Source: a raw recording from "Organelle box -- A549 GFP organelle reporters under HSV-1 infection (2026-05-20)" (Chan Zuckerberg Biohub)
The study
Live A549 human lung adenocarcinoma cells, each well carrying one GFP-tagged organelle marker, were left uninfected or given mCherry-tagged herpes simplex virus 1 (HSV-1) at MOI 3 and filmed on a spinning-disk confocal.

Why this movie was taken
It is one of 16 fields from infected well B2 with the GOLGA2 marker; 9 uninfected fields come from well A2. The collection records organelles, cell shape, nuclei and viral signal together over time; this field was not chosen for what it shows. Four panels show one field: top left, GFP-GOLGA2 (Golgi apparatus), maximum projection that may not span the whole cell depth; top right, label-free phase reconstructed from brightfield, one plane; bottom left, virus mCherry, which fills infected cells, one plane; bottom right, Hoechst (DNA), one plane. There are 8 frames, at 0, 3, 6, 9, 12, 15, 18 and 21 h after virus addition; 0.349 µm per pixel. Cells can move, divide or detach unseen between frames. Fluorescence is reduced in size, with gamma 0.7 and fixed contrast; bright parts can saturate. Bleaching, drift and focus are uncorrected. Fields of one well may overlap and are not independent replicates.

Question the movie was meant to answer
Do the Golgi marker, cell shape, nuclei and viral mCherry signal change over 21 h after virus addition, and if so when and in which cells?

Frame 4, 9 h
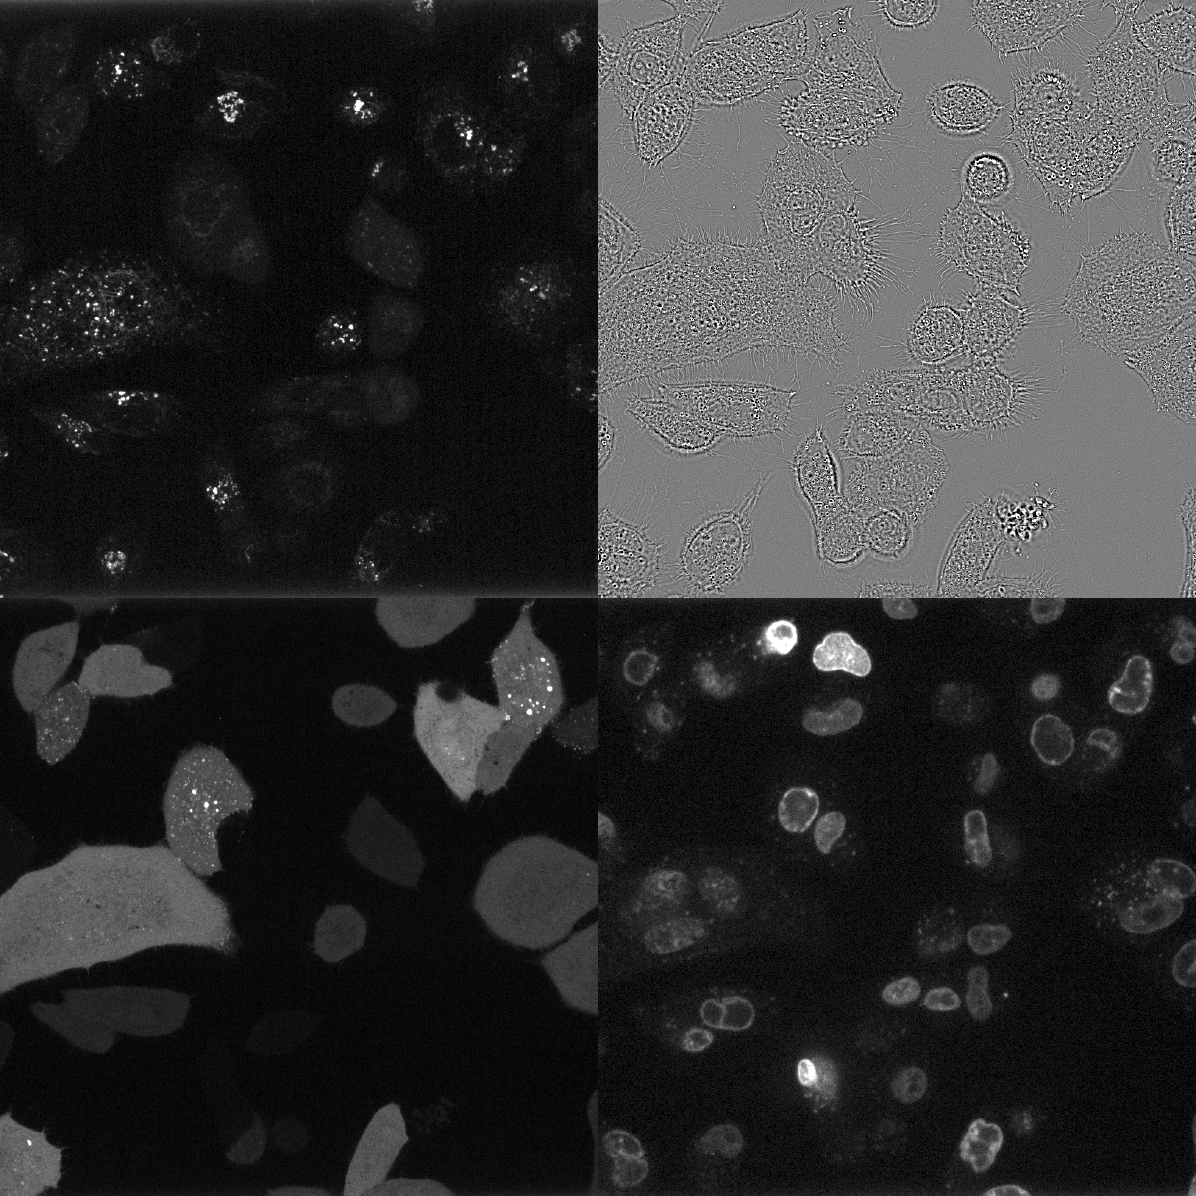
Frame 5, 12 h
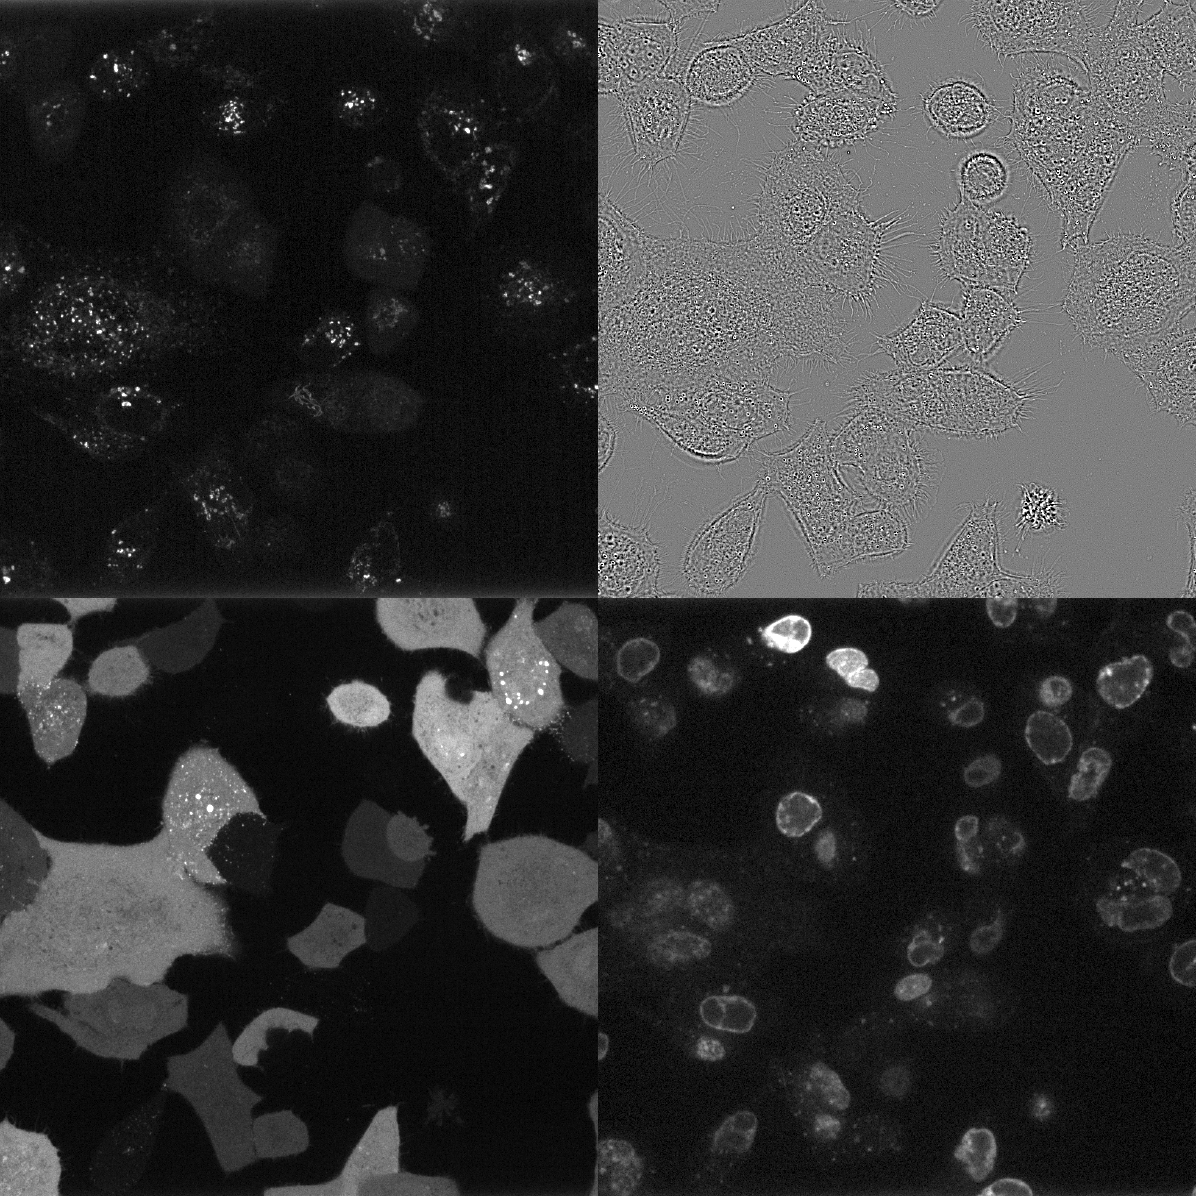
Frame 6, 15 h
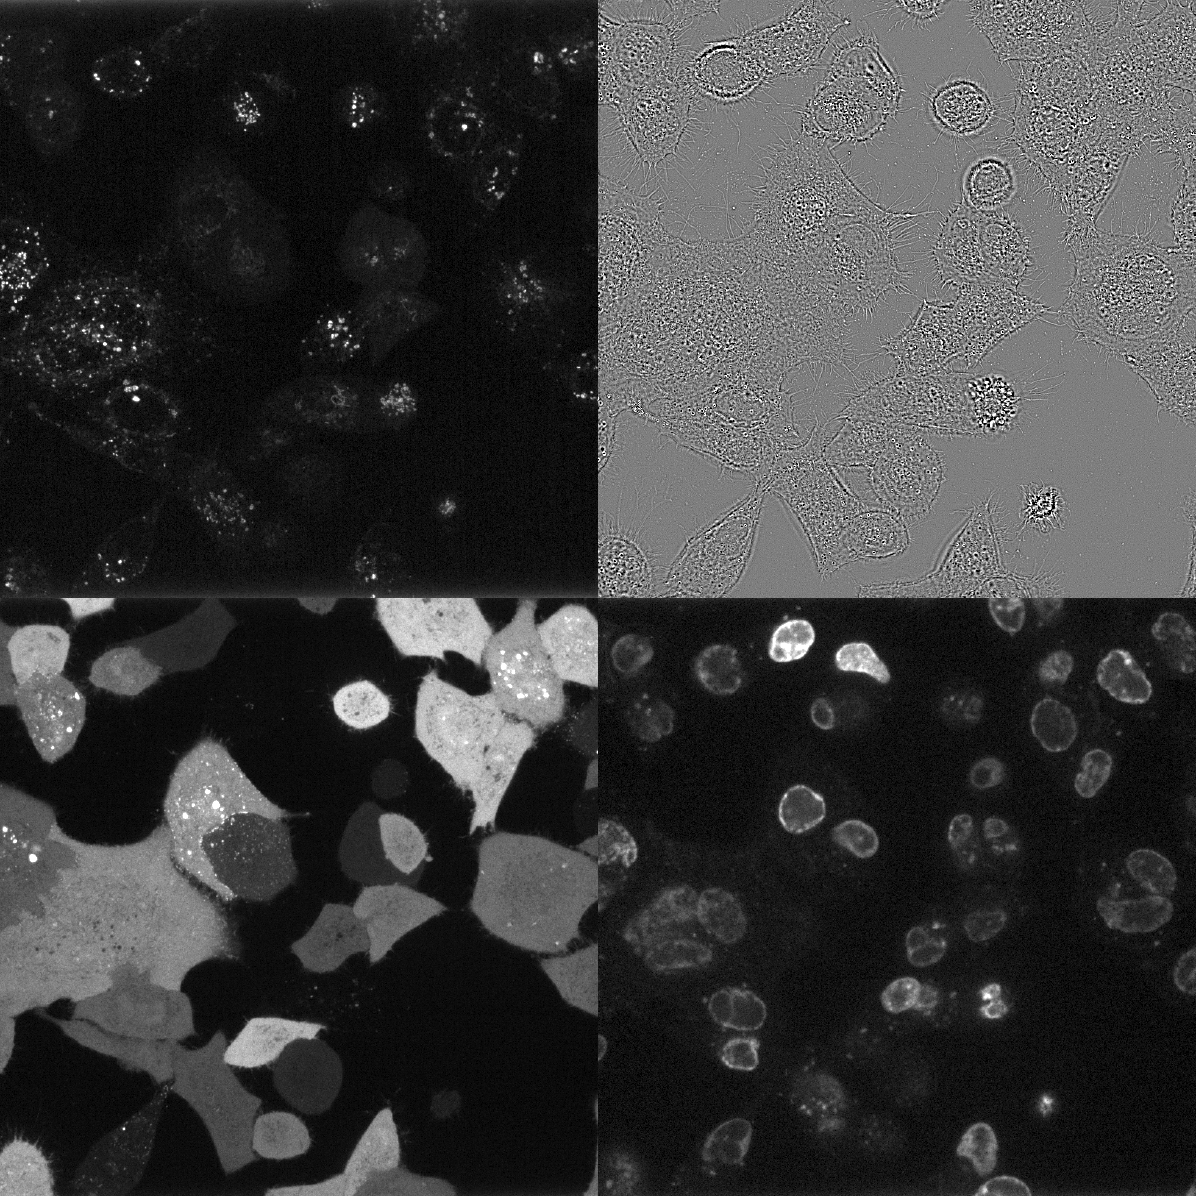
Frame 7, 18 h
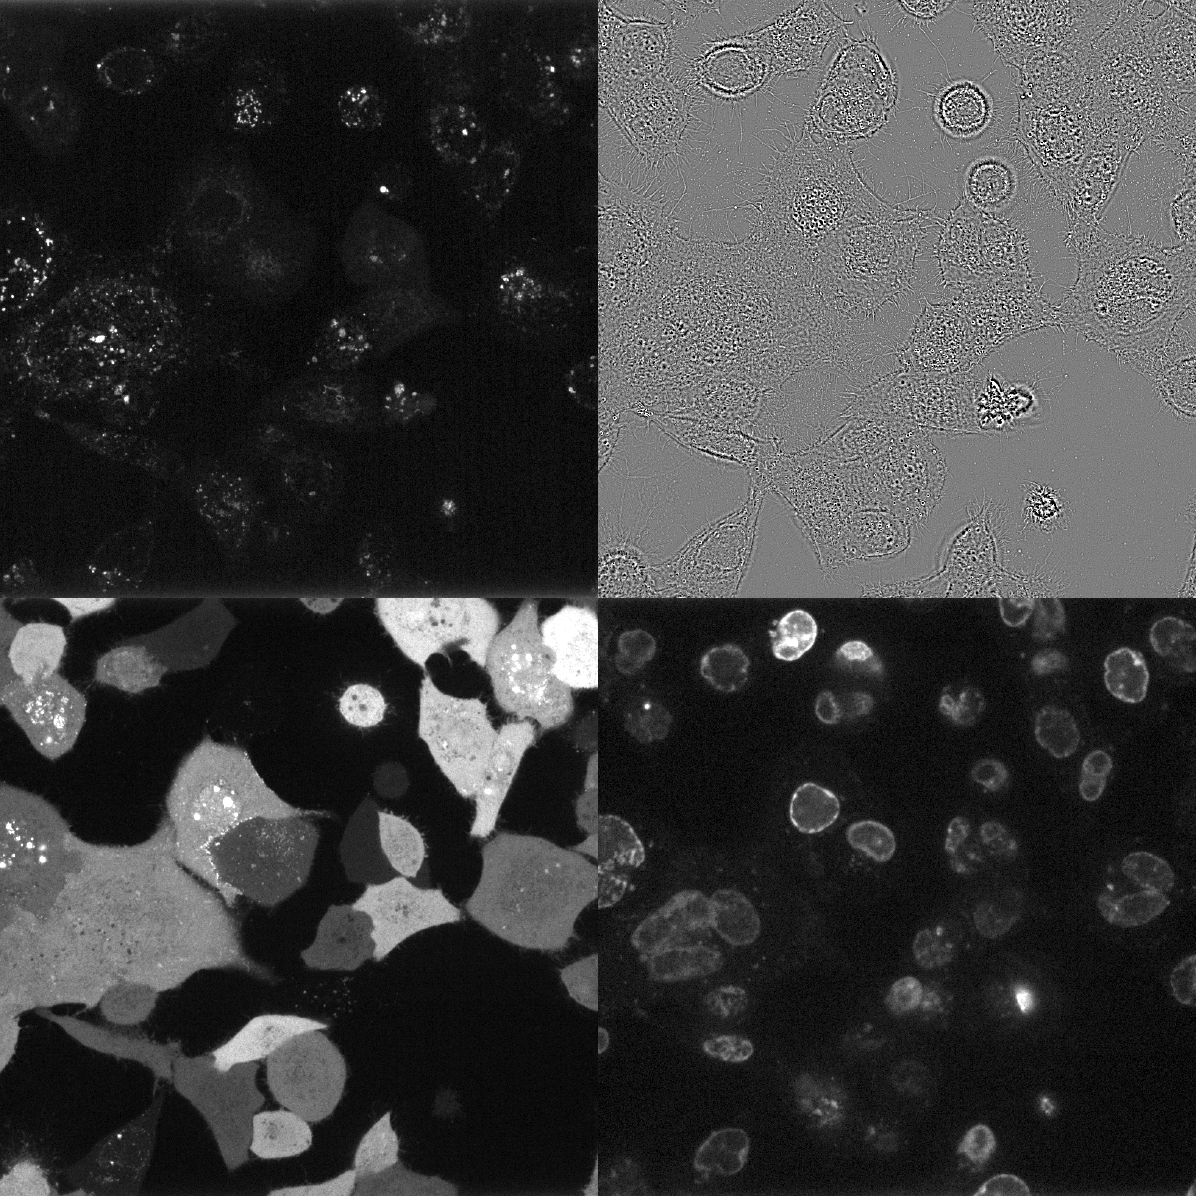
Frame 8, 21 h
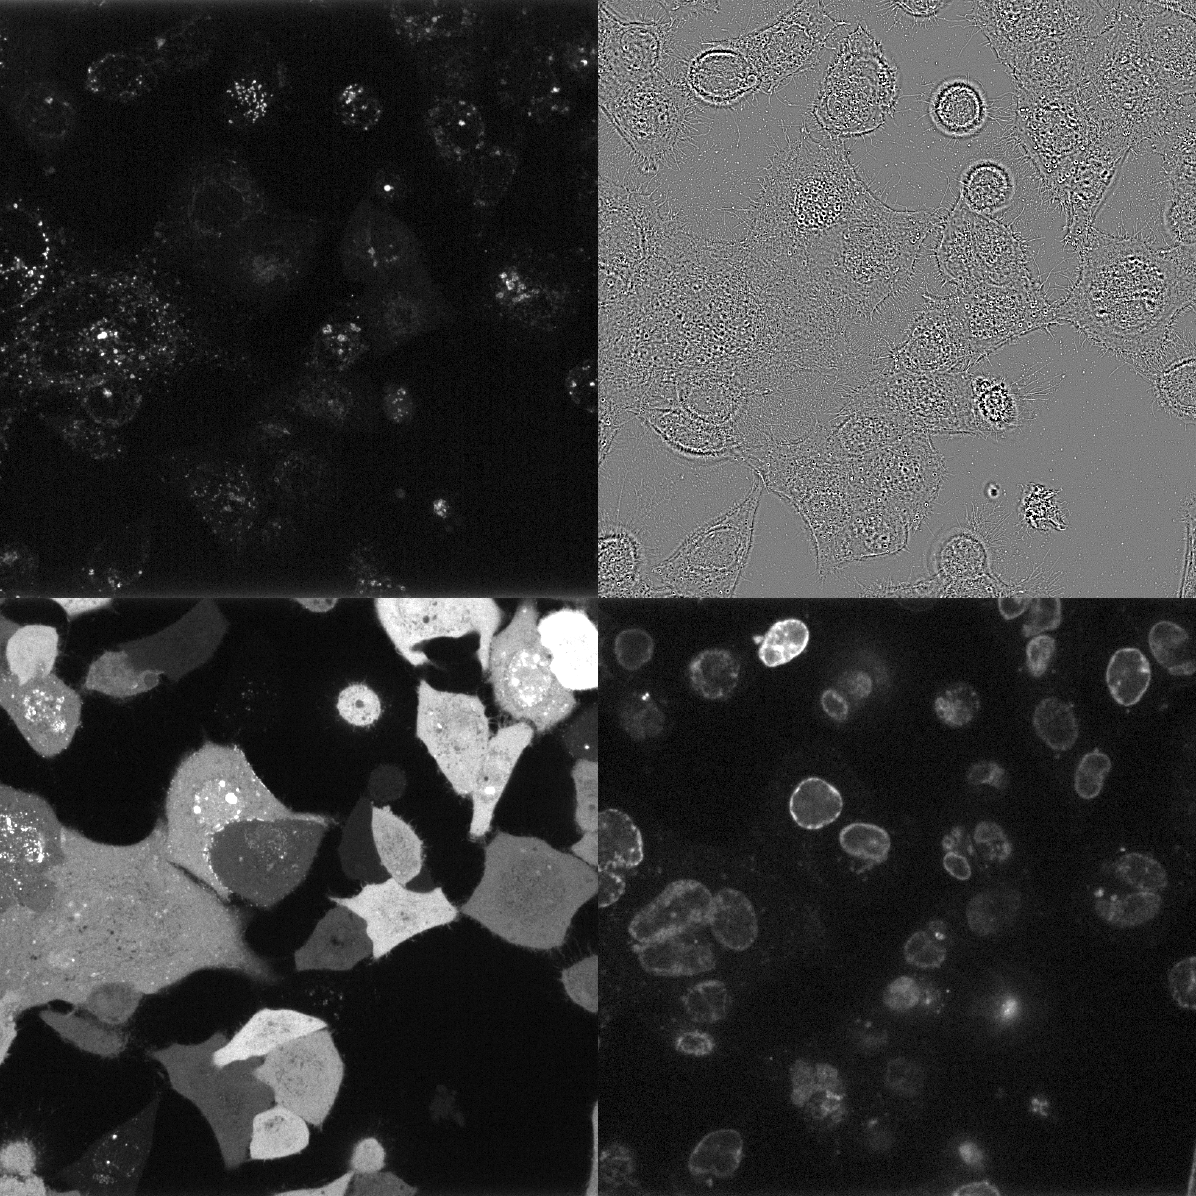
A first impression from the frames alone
Late cells switch on after pressing into already bright cells, possibly local second-round infection. Seen: a dark cell indents the punctate cell at 9 h, is faint at 12 h and brighter by 15 h. A second dark cell occupies the concavity of a crescent-shaped positive cell at 12 h, is faint at 15 h and brightens at 18 and 21 h. Contact with a brighter cell precedes detectable reporter in both. Inference: these cells may have been infected by the neighbour rather than by the inoculum. At MOI 3 a small uninfected fraction is expected, and the timing allows new virus from early cells. Slow expression of inoculum virus explains it equally well, since onset varies between cells.

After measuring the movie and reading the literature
Late-glowing cells beside bright ones: donor unproven
Two herpes-exposed cells touching already glowing neighbours began to glow hours later, but they touched before anything glowed and, in four fields, touching cells lit up no more often than others, so a slow start from the first dose explains one cell well and the other remains undecided.

A herpes-infected cell makes new virus within hours, so a cell that lights up late beside a bright one may have caught it from that neighbour, or may be slow to express virus received at the start. The deciding experiments, blocking entry after the inoculum or using two virus colours, cannot be run on these movies, and the contact tests that can be run do not show that neighbours cause late onset.

The order is real in 2 of 2 pairs. Cell A is dark at 9 h (grey 10) and on at 12 h (23), its neighbour on at 6 h (20). Cell B is dark at 12 h (11) and on at 15 h (37), the crescent cell barely on at 9 h (14). But in both pairs the cells touched, or shared a clump, by 3 h, before either glowed. Contact coming first therefore says nothing about who infected whom.

If neighbours transmitted infection, dark cells beside a cell already positive for 6 h or more should switch on more often. They did not: 5 of 12 intervals against 14 of 29 without such a neighbour (p=0.60). Contact without the delay gave 12 of 18 against 37 of 88 (p=0.17). A looser test was positive (odds ratio about 3), but can count a cell's own faint cytoplasm. The samples are small and from one well, so a moderate effect remains possible.

Dark cells had usually reacted early. Between 3 and 6 h the dark nuclei shrank in 4 of 4 infected fields, and cell cover fell in 4 of 4 while rising in 2 of 2 controls. This suggests that most were already infected, although a reaction of the whole well is not excluded. A follows this pattern: it had rounded up by 6 h. B does not: its nucleus kept its size until 12 h, which fits later infection.

I therefore read A as a slow start from the inoculum (about 85%) and leave B open (about 50% slow start, 30% infection from a touching cell, 15% from elsewhere). In B_2_7 one near-dark cell indents a bright cell at 6 h and is on by 9 h (13, then 60), so the same arrangement arises at a time probably too early for second-round virus.

The fluorescence is a single plane, so projection did not create this; three-hour gaps and 8-bit display can shift onset by about a frame. Late starters are already in print: PMC6570482 filmed later onset peaks at 8 and 11 h and judged them probably secondary, and PMC5671993 shows onset varying by over 3 h from one inoculum. What remains new is two examples and a small negative contact count.

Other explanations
1. Second-round infection of B by a touching cell: about 30% (crescent or the lower neighbour, both faintly on at 9 h). Timing permits it: published progeny from about 6 h, B on at 12-15 h. For A: about 7%.
2. Second-round infection from a more distant cell or the medium: about 15% for B, 5% for A.
3. Shared local state or dose making neighbours start together: can explain the loose association. Reporter level is clustered at 6 h in 2 of 4 fields (Moran 0.40, p=0.0035; 0.65, p<0.001), not in B_2_7 (p=0.43), weak in B_2_12 (p=0.09).
4. Well-wide reaction to added material, or well differences, rather than infection, shrinking dark cells at 6 h: possible; infected and control cells are in different wells, one well each. It would weaken the argument that A was already infected.
5. Focus, overlap or haze: unlikely to create the order; A is 23 against 12 outside at 12 h and B 37 against 12 at 15 h, with sharp borders. May shift detection of rounded cells.
6. Fusion with the neighbour: unlikely (<3%); intensity borders persist to 21 h.

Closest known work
Nearest: PMC6570482 (eLife 2019, opened in passages): live imaging of HSV-1 ICP4-YFP in fibroblasts at MOI 2, primary onset mostly 1-4 h, later peaks at 8 and 11 h judged probably secondary infection because progeny appear from 6 h. Same: late starters in live single cells and the same inference. Differs: fibroblasts, an earlier viral reporter, no contact analysis in the passages read.
PMC5671993 (2017, opened in passages): HSV-1 mCherry in Vero at MOI 5; onset differs by more than 3 h after one inoculum, mostly 100-300 min. Differs: earlier onsets, shorter filming.
PMC10901367 (2024, opened in passages): neurons isolated in drops, onset 4.9 +/- 2.0 h at 1 PFU, so hours of spread without neighbours. Differs: neurons.
PMC10374626 (2023, opened in passages): mostly fixed HeLa, some A549; describes secondary infections and changed uninfected neighbours. Differs: not tracked live.
PMC4810564 (opened in passages): superinfection exclusion, indirect. PMC5962101: cell-to-cell spread and fusion, abstract only.
Left as new: only these two example cells and a small negative contact count in A549.

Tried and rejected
Loose contact test: positive, set aside because exposure can include own cytoplasm. A threshold of SD>5 for phase coverage counted almost everything as cell and was replaced by SD>12, which shows control and infected fields diverging. Hoechst rim/centre ratio did not separate infected from control usefully (control 0.97, positive 0.89, dark lower at 6 h), so the claim of early chromatin change in A is dropped. Nuclear area also varies with focus and rounding. Isolated late starters: the two inspected are near or touching a neighbour in phase, so not clean counterexamples. Growth aligned to onset: later groups dimmer (192, 142, 119 at the second point), A 115 and B 270, not decisive. Patches meant for dark holes in B_2_13 missed them, unused. Main tracks 2, 10 and 31 stayed at grey 9-14 to 21 h but may be dying or non-expressing. A few control nuclear objects exceed threshold, probably at the bright panel edge. Only 4 of 16 infected fields and 2 of 9 controls opened.
Raw-data handling: mCherry is one plane, so it is not a projection or average; gamma and 8-bit steps can hide the first faint signal, saturation affects only bright cells, and 3 h gaps hide contacts and exact onset. These can shift onset by up to a frame but do not create the order.

